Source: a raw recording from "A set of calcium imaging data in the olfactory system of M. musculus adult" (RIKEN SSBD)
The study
In vivo two-photon GCaMP imaging of sensory neurons in the epithelium, their axon terminals in olfactory bulb glomeruli, and mitral/tufted cells. The collection compares activity during nasal airflow with activity during odors at several dilutions.

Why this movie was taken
One trial of many, not chosen for what it shows. Living, tracheotomized mouse; GCaMP3 in mitral/tufted cells (dendrites in glomeruli, inferred); artificial sniffing, one cycle per 0.6 s (inferred). Odor "Hex" (hexanoic acid or hexanal) 1:100, given for 12 s; stimulus times were not recorded, and onset near 55 s (so end near 67 s) is inferred from other sampled trials of the series. Both panels show the same 286 x 24 µm strip, 0.66 µm per pixel. Top: fluorescence, gray. Bottom: dF/F against 48-53 s; black no change, red +30%, yellow +80%, white +150% or more, blue -25%, cyan -50%; 4 µm blur, detector offset not subtracted. 292 frames, 0.096 s apart, each the mean of 3 scans, from 48.0 to 75.9 s of an 81 s recording. No motion or bleaching correction, so drift or dimming can mimic signal.

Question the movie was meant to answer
Does fluorescence in this strip change with the odor or the sniff cycle, and if so when, where and in which direction?

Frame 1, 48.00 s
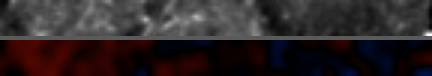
Mitral and tufted cells, the output neurons of the olfactory bulb, each send an apical dendrite into a glomerulus, where its tuft receives glutamate from the axons of sensory neurons that share one odorant receptor. Spikes and synaptic input bring calcium into these tufts, and GCaMP3 reports it fast enough to follow a sniff: in beating heart cells its signal rose in about 60 ms and decayed in about 220 ms [PMC4630588]. Periglomerular and short-axon cells inhibit the same tufts, so an odor can raise or lower their calcium. Airflow alone can also drive the circuit, because many sensory neurons are mechanosensitive; the experiment asks what hexanoic acid or hexanal adds to, or takes from, that sniff-locked activity.

No odor is expected for about 7 s, so whatever the tufts do now comes from artificial sniffing or from spontaneous activity. Mottled, partly fibrous neuropil fills the strip in brighter and dimmer territories with dark gaps between them, probably neighboring glomeruli separated by unlabelled periglomerular cells or vessels. The territory at one end sits modestly above its own baseline mean, about 6% on average and 10% in places, while the dimmer half lies near its mean. Because this frame belongs to the baseline window, that rise may be one phase of airflow-driven or spontaneous activity; a single frame cannot separate this from noise or drift.

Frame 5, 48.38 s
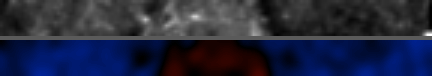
The tufts are active before the odor: their calcium swings within a fraction of a second, with different timing in neighboring glomeruli. The territory at one end, about 6% above its mean at the start, falls steadily across its whole width to about 11% below it. The central territory instead rises, peaks near 7% about 0.2 to 0.3 s in, and has begun to fall. The dim territory beyond it sinks gradually from near its mean to about 9% below.

These borders follow the dark gaps in the neuropil, which supports separate glomeruli, each with tufts sharing input from one receptor type. Bright landmarks stay in place, and the opposite changes argue against lateral drift, bleaching or random noise, though axial movement could still brighten one territory as it dims another. Airflow is the likely drive, with mechanosensitive input and local inhibition probably setting each glomerulus's phase. The interval covers only about two-thirds of a presumed sniff, so repetition is needed to distinguish sniff-locking from spontaneous activity.

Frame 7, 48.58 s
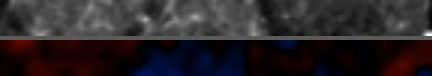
The tufts reverse phase: the end territory that had fallen about 11% below its mean climbs to roughly 4% above it in 0.2 s, while the central glomerulus drains from about 4% above its mean to slightly below. The end and dim territories are now close to where they stood 0.58 s ago, and only the central one is lower. That return fits the presumed 0.6 s sniff and favors airflow drive over random activity, though one cycle is not proof. Probably each inhalation excites the two brighter glomeruli at different delays, with receptor sensitivity and periglomerular inhibition setting the lag.

The dim half recovers from about 9% below its mean to slightly above baseline, and its far end goes a little higher, starting at a small spot that then spreads; this may be a separate group of tufts or dendrites. A rhythm alone cannot yet establish calcium, since axial tissue movement could follow the same cycle.

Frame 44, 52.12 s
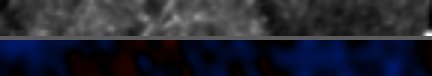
The tufts stay in their pre-odor, airflow-only state, and their calcium now repeats at about the presumed 0.6 s sniff over six cycles. The end glomerulus is the steadiest: it peaks every 0.58 to 0.67 s, swinging from roughly 6-11% below its mean to 2-12% above. The central glomerulus is less reliable. It reaches about 10% at 48.77 and 49.92 s but barely pulses near 49.3 s, and it lies mostly below its mean from 50.4 to 51.5 s before a small peak at 51.74 s. Its clearer peaks come about 0.1 s after the end glomerulus, so the two look opposed at some moments without being in antiphase.

The dim half pulses too, by up to about 10%, and ends about 6% below its mean. Its far end rises and falls with the rest, which weakens my suggestion of a separate tuft group there.

Such regular return favors airflow drive. Probably the end glomerulus receives strong mechanosensitive input on each inhalation, while the central one gets weaker or later input, or more inhibition that varies from sniff to sniff. These unprompted swings of about 10% are the background an odor response must exceed or outlast.

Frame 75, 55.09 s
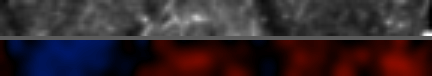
The tufts run through five more airflow cycles, and at the very end the dim half takes a larger step than any before it. The end glomerulus peaks at 52.22, 52.89, 53.47, 54.04 and 54.71 s, from about 6-9% below its mean to as much as 10% above, and the central one peaks with it or about 0.1 s later at 3-11%. The dim half pulses more weakly from a slightly low level, with troughs 7-10% below its mean near 53 s, a crest near 5% above at 54.1 s, and another trough 7% below at 55.00 s. Its rise near 54.1 s was therefore one sniff pulse.

At 55.09 s the dim half climbs from 7% below its mean to about 8% above within one 0.1 s frame, twice its largest earlier step, and most at its far end, near 12%. The central glomerulus rises alongside it to about 7%, while the end one is still about 6% below.

The inferred odor onset falls here and an airflow pulse is also due, so this may be the first odor reaching the tufts or only a strong inhalation. Stronger glutamate release or weaker periglomerular inhibition could produce it, and so could a small focal shift. Persistence over the coming sniffs will be the test.

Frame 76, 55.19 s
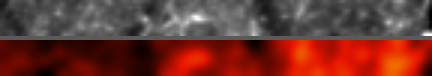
The tufts in the dim half take up calcium abruptly and together, probably on the first inhalation carrying odor. Having begun to rise one frame earlier, they now go from about 8% above their mean to roughly 25-45% within 0.1 s, past the swings of about 10% in the airflow-only period. The rise spans the whole territory, strongest at its far end and beside the gap facing the central glomerulus, so many tufts probably receive a synchronous burst of sensory glutamate.

The central glomerulus climbs less, to about 20% with a patch above 30%, and the end one only recovers from below its mean to about 9% above, a level reached in ordinary sniffs. The dim half rises most, although the unsubtracted offset should damp its change, which argues against a uniform brightness change. Landmarks hold position, though axial movement remains possible. Whether this outlasts a sniff is still the test.

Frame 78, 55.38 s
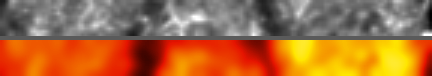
Mitral and tufted tufts in all three territories now fill with calcium, so the response probably reflects broad sensory drive rather than one tuned glomerulus. The end glomerulus, only about 9% above baseline a moment ago, joins about 0.1 s after the dim half: it jumps to about 30% in one frame, then rises more slowly to 35-50%, well beyond an ordinary sniff pulse. The central one climbs in more even steps to about the same level, while the dim half keeps rising to about 65-85%.

In other work, concentrated odors recruit lower-affinity receptors, and stronger input fires mitral and tufted cells earlier; both could explain this order. Axial movement now fits poorly, because every territory brightens with its landmarks in place and the dim half rises most although offset should damp it. The response has not yet outlasted a sniff.

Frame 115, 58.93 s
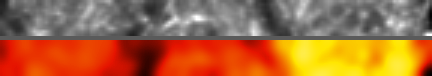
The tufts pass the persistence test: their calcium stays raised over about six presumed sniffs, and it pulses with each one in all three territories. GCaMP3 decays within a few hundred milliseconds, so sensory glutamate is probably renewed by each odor-laden inhalation; one spike burst could not hold calcium this high.

The end glomerulus peaks at 56% at 55.96 s and 50% one sniff later, then at about 41-45%, falling to 17-30% between peaks. The central one peaks at 33-42% and falls to 10-20%, so its tufts empty by about half or more on every sniff. The dim half climbs to about 112% at 56.06 s and 110% at 56.6 s; its peaks then decline to about 80% by 58.4 s, and its floor sinks faster, from 95% at 56.25 s to about 50% at 58.74 s, before the next rise reaches 78%.

The dim half's shallow early pulses and later decline fit strong sensory drive that then adapts. In other work, higher odor concentration weakened the inhalation rhythm of glutamate input and increased its adaptation [PMC8059884]. Periglomerular inhibition of tufts, or GABA acting on sensory terminals, could also lower the floor. Landmarks stay put, and the unequal declines fit bleaching poorly.

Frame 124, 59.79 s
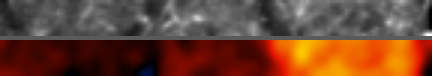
The tufts keep pulsing with airflow in all three territories, on different floors, and their calcium drops a little lower on the second of two sniffs. The end glomerulus falls from about 37% above its mean at 59.03 s to 14%, rebounds only to 24% at 59.51 s, then drops to 7%. The central one falls from 39% to 16%, rebounds to 35%, then drops to 13%. Each inhalation probably brings a glutamate burst, and inhibition helps end it. The dim half swings less for its size, from about 88% to 60%, back to 71% at 59.60 s, then to about 53%, so its tufts probably keep substantial input between inhalations or clear calcium slowly. Its rebound also comes about 0.1 s after the others.

The end tufts lose a third of their peak from one sniff to the next while the central tufts keep most of theirs, perhaps because their sensory neurons adapt at different rates or inhibition grows unequally. The falls are largely synchronous, so axial movement could contribute, although a drop over 0.2 to 0.3 s is within GCaMP3's reach and the landmarks keep their pattern.

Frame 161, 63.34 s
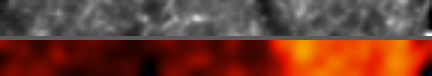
The odor response declines slowly while all three sets of tufts still pulse through six more sniffs, at about 0.6 s each. The dim half's peaks fall from about 73% at 60.28 s to 53% at 63.25 s and its troughs from about 49% to 27%, so its tufts never empty. Its sensory neurons are probably driven strongly enough to keep some input going between inhalations.

The two brighter glomeruli change rank. The end one, which responded more strongly at first, now peaks at only 13-23% and empties to within a few percent of its mean, close to its airflow-only range. The central one keeps peaks of 25-37% over troughs of about 7-14%, clearly beyond its airflow-only swings. By 63.34 s all three are falling from another peak.

The end glomerulus probably loses odor drive faster, through receptor adaptation or growing inhibition. In other work, weaker glomerular responses after 30 s of odor were traced mainly to reduced peripheral input [PMC4585128]. Bleaching fits poorly, because the central and dim tufts fade at different rates from the end ones.

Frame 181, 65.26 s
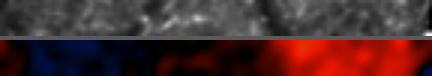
The tufts still pulse with airflow late in the odor, and all three territories now rise and fall almost together. Calcium dips near 63.5, 64.05, 64.69 and 65.26 s and rebounds near 63.8, 64.35 and 64.97 s, roughly the presumed 0.6 s sniff. The central glomerulus reaches about 21-23% above its mean on each rebound, the end one 10-15%, and the dim half 45-55%.

Before odor, the central glomerulus usually trailed the end one by about 0.1 s; now their peaks fall within one frame of each other. Odor-driven glutamate release probably recruits the central tufts earlier in the sniff than airflow alone did. Synchronous axial movement could add to these swings, although landmarks hold position.

The dim half never empties, but both its peaks and its troughs sink, the peaks from about 55% to 45% and the troughs from 35% to 25%. The end glomerulus finishes slightly below its mean. Adaptation or stronger inhibition after each inhalation could lower the response. Because the inferred odor end is still ahead, the latest low is not evidence of offset.

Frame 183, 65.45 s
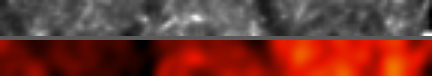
The tufts respond to another presumed inhalation, so input from the nose still reaches all three territories late in the odor. The central glomerulus leads: it climbs from about 3% above its mean to 11% in the first 0.1 s, then to about 20%, with its bright punctum near 30%. The end glomerulus first only recovers to its mean, then rises to about 10%. The dim half starts later, moving from roughly 25% to 27% and then to about 34%, with patches above 40%.

Each inhalation probably delivers a fresh glutamate burst, and in the dim half it adds to calcium left from earlier sniffs. Because the dim half has only begun to rise, its smaller gain so far cannot show weaker drive or stronger inhibition. The slight stagger, close to frame resolution, suggests different input delay or inhibition, and fits synchronous axial movement less well, though movement may still contribute.

The end glomerulus's dip below its mean was a sniff trough, not lasting loss of drive. Airflow alone could produce a rise this small there; the dim half's raised floor remains the clearer odor effect.

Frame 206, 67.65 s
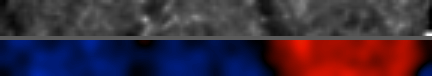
The tufts complete one more inhalation response and take up calcium on two others, then lose it in all three territories, probably because odor input is ending. The dim half peaks at about 48% at 65.65 s, 56% at 66.22 s and 54% at 66.80 s, over troughs of 32-34%. It then slides without a true rebound to about 28%, with only a faint shoulder at 67.56 s, and reaches about 21% by 67.65 s, its lowest since the response began.

The two brighter glomeruli part at this point. The central tufts fall from 21% at 66.80 s through their mean near 67.25 s with no further pulse. The end tufts give one more small pulse, about 8% at 67.28 s, no larger than their airflow-only pulses. By 67.65 s both lie about 10% below their means.

A pulse in the end glomerulus without one in the others suggests that airflow continues while the odor leaves, which fits the inferred odor end. Lingering inhibition could push the tufts below baseline, but airflow troughs reach as low, and axial movement may add to this strip-wide dimming.

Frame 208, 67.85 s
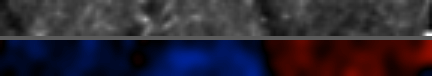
The dim half's tufts clear most of their remaining odor calcium and return to the airflow-only range. They fall from about 21% above their mean to 13% in the first 0.1 s, then to roughly 8%, with one patch near baseline. This fits calcium extrusion and GCaMP3 unbinding once glutamate input stops; a decay over a few hundred milliseconds is what the indicator allows [PMC4630588], so neither active inhibition nor a focal shift is needed to explain its speed.

The other two glomeruli separate again. The end one recovers from about 10% below its mean to around 5% below, cresting about one sniff after its previous small pulse, while the central one sinks slightly further, to about 11% below. Such mismatch resembles the pre-odor airflow state, and weakens the strip-wide axial dimming I raised at 67.65 s. The dim half therefore keeps falling while an airflow pulse passes through the end glomerulus, which supports odor offset. Its far margin brightens instead, but a fine process shifts there, so that is probably movement.

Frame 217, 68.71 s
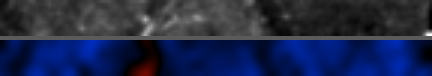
The dim half's tufts lose the last of their odor calcium and fall below baseline, so offset now looks secure. From roughly 8% above their mean they pass through it within 0.2 s, reach about 9% below by 68.33 s, then sink slowly to about 13%. No rebound appears over more than one presumed sniff, although airflow apparently continues: the end glomerulus dips at 68.1-68.2 s, recovers nearly to its mean by 68.42 s, and dips again from 68.71 s, about one sniff later.

The undershoot slightly exceeds most airflow-only troughs. Adapted sensory neurons may release less airflow-driven glutamate, or periglomerular inhibition or hyperpolarization after prolonged firing may linger; bleaching could add a little. The central glomerulus recovers only slightly, to about 10% below. The bright process bordering it rises 10-20% against its surroundings, perhaps a separate dendrite or slight axial movement.

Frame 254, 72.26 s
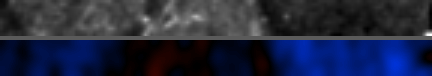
The dim half's tufts stay below their pre-odor calcium for the whole 3.5 s, and they have nearly stopped pulsing with airflow. They remain about 13-17% down, deepest near their far end, with no recovery about 5 s after the inferred odor end, and their sniff-paced ripple is now only 1-2%, against about 4% before the odor. GCaMP3 lag cannot hold a signal this low.

The end tufts meanwhile keep pulsing about every 0.6 s, from 11-15% below their mean up to between 9% below and their mean. The central tufts pulse more weakly, mostly between 15% and 4% below, with crests just above their mean at 71.50 and 72.17 s. Air therefore still drives the neighbors, so the dim half has lost both level and rhythm locally.

Adapted sensory neurons are the simplest explanation, since the most strongly driven territory lost most. In other work, suppressed mitral and tufted calcium nearly always came with suppressed glutamate input [PMC8059884]. Lingering inhibition or hyperpolarization after firing could add to it. Unequal recovery fits uniform bleaching poorly, though a slow focal shift remains possible.

The bordering process brightens, fades and returns, which favors slight movement over steady dendritic activity.

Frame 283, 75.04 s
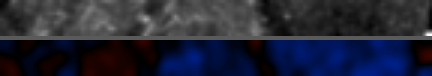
The end glomerulus is back in its airflow-only rhythm, the central one nearly so, while the dim half's tufts still hold less calcium than before the odor, about 8 s after its inferred end. The end tufts pulse about every 0.6 s, from 7-12% below their mean to 2-4% above, with one larger pulse of about 11% at 73.89 s. The central tufts crest at about 4% at 72.84 s, fall to 5-10% below, return to their mean for a few frames near 74.4-74.75 s, then dip again. That weaker, less regular course resembles their pre-odor behavior, probably reflecting their own balance of airflow drive and inhibition, though they still average about 5% low.

The dim half wavers between about 10 and 16% below its mean, a little shallower at the end than near 72 s, and its ripple remains small. Uniform bleaching would not spare the end tufts, so receptor adaptation or lingering inhibition remains likely, though a slow focal shift could contribute.

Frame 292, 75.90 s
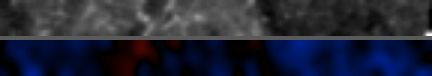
The end and central glomeruli complete about one airflow cycle with their pre-odor stagger, so sniff-paced signaling has resumed there. The end tufts fall from near their mean to about 10% below it by 75.42 s, rebound to a few percent above by 75.6-75.7 s and have dropped again by 75.90 s. The central tufts are lowest about 0.1 s later, at 75.52 s, and come within 1-2% of their mean by 75.80 s. This lag resembles the pre-odor one, probably reflecting different input timing or inhibition, although slight axial movement may add to it.

The dim half's tufts stay about 8-13% below baseline, nearly 9 s after the inferred odor end. They average about 10% low over this last second, against about 15% near 71 s, so a slow, partial recovery may have begun. The territory most strongly driven by odor thus keeps the longest deficit. Adapted receptors or lingering inhibition that wears off slowly would fit; local bleaching would not recover, but slow focal drift cannot be excluded, and the movie ends before recovery is complete.

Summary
Mitral and tufted cells send dendritic tufts into glomeruli, where sensory axons excite them with glutamate and local interneurons inhibit them. GCaMP3 reports the resulting calcium. Three territories, probably neighboring glomeruli, share this strip. From 48 to 55 s, with airflow only, their calcium pulses by about 10% every 0.6 s, most steadily in the end territory, with the central one weaker and about 0.1 s later. From 55.09 to 55.38 s all three brighten, the dim half and central territory first, probably on the first odor-laden inhalation. The dim half reaches about 112% near 56.1 s, the end territory 56%, and the central one 43%. The response then declines under continuous pulsing: by 63-65 s peaks are about 45-55% in the dim half, 21-25% in the central and 10-19% in the end territory. After a last shared peak at 66.80 s, calcium falls in all three. The dim half crosses baseline near 68 s, sinks to about 15% below it, nearly stops pulsing, and is still about 10% low at 75.90 s, while the end territory keeps its airflow rhythm.

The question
Largely answered. Fluorescence rises in all three territories at the inferred odor time, most in the dim half, and falls near the inferred odor end, leaving a lasting decrease; three sibling trials repeat the rise near 55.1-55.3 s, the fall near 67 s and the decrease. Unrecorded stimulus times and no blank trial leave the odor's causal role very likely rather than proven. Fluorescence also cycles about every 0.60 s, through most of the recording in all three territories, on top of the odor response. Lateral movement at that rhythm is negligible, and landmarks brighten in proportion to their territory, so tissue movement is unlikely to be the main cause. Without a recorded sniff signal, locking to the sniff is inferred from the period, and axial movement is not fully excluded.

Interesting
1. The most strongly driven tufts lose both calcium level and airflow rhythm after the odor: the dim half sits 10-15% low and its ripple drops from about 4% to 1-2%, while the end territory keeps pulsing. All four trials show this, yet other recordings of the field start with the dim half bright again, which argues against permanent bleaching or steady focal drift. Adapted sensory neurons would explain it; lingering inhibition or hyperpolarization could too. I am confident of the change, less of its cause. Blank trials and imaging of sensory terminals or glutamate would separate these.

2. Odor removes the lag between the end and central tufts: about 0.06-0.08 s in airflow, near zero during odor, in this trial and its siblings. Strong sensory input may recruit the central tufts earlier in the sniff. Confidence is moderate, because the shift is less than one frame. Faster imaging with airflow recorded and GABA receptors blocked would test it.

3. The dim half keeps a raised floor between pulses, while the others fall much nearer baseline. Its input may outlast each inhalation, or its calcium may clear slowly. I am confident of the floor, but not its cause; after offset it cleared within about half a second. Its low resting fluorescence complicates amplitude comparisons. Varying sniff interval and concentration, with glutamate-sensor imaging and offset correction, could distinguish these.

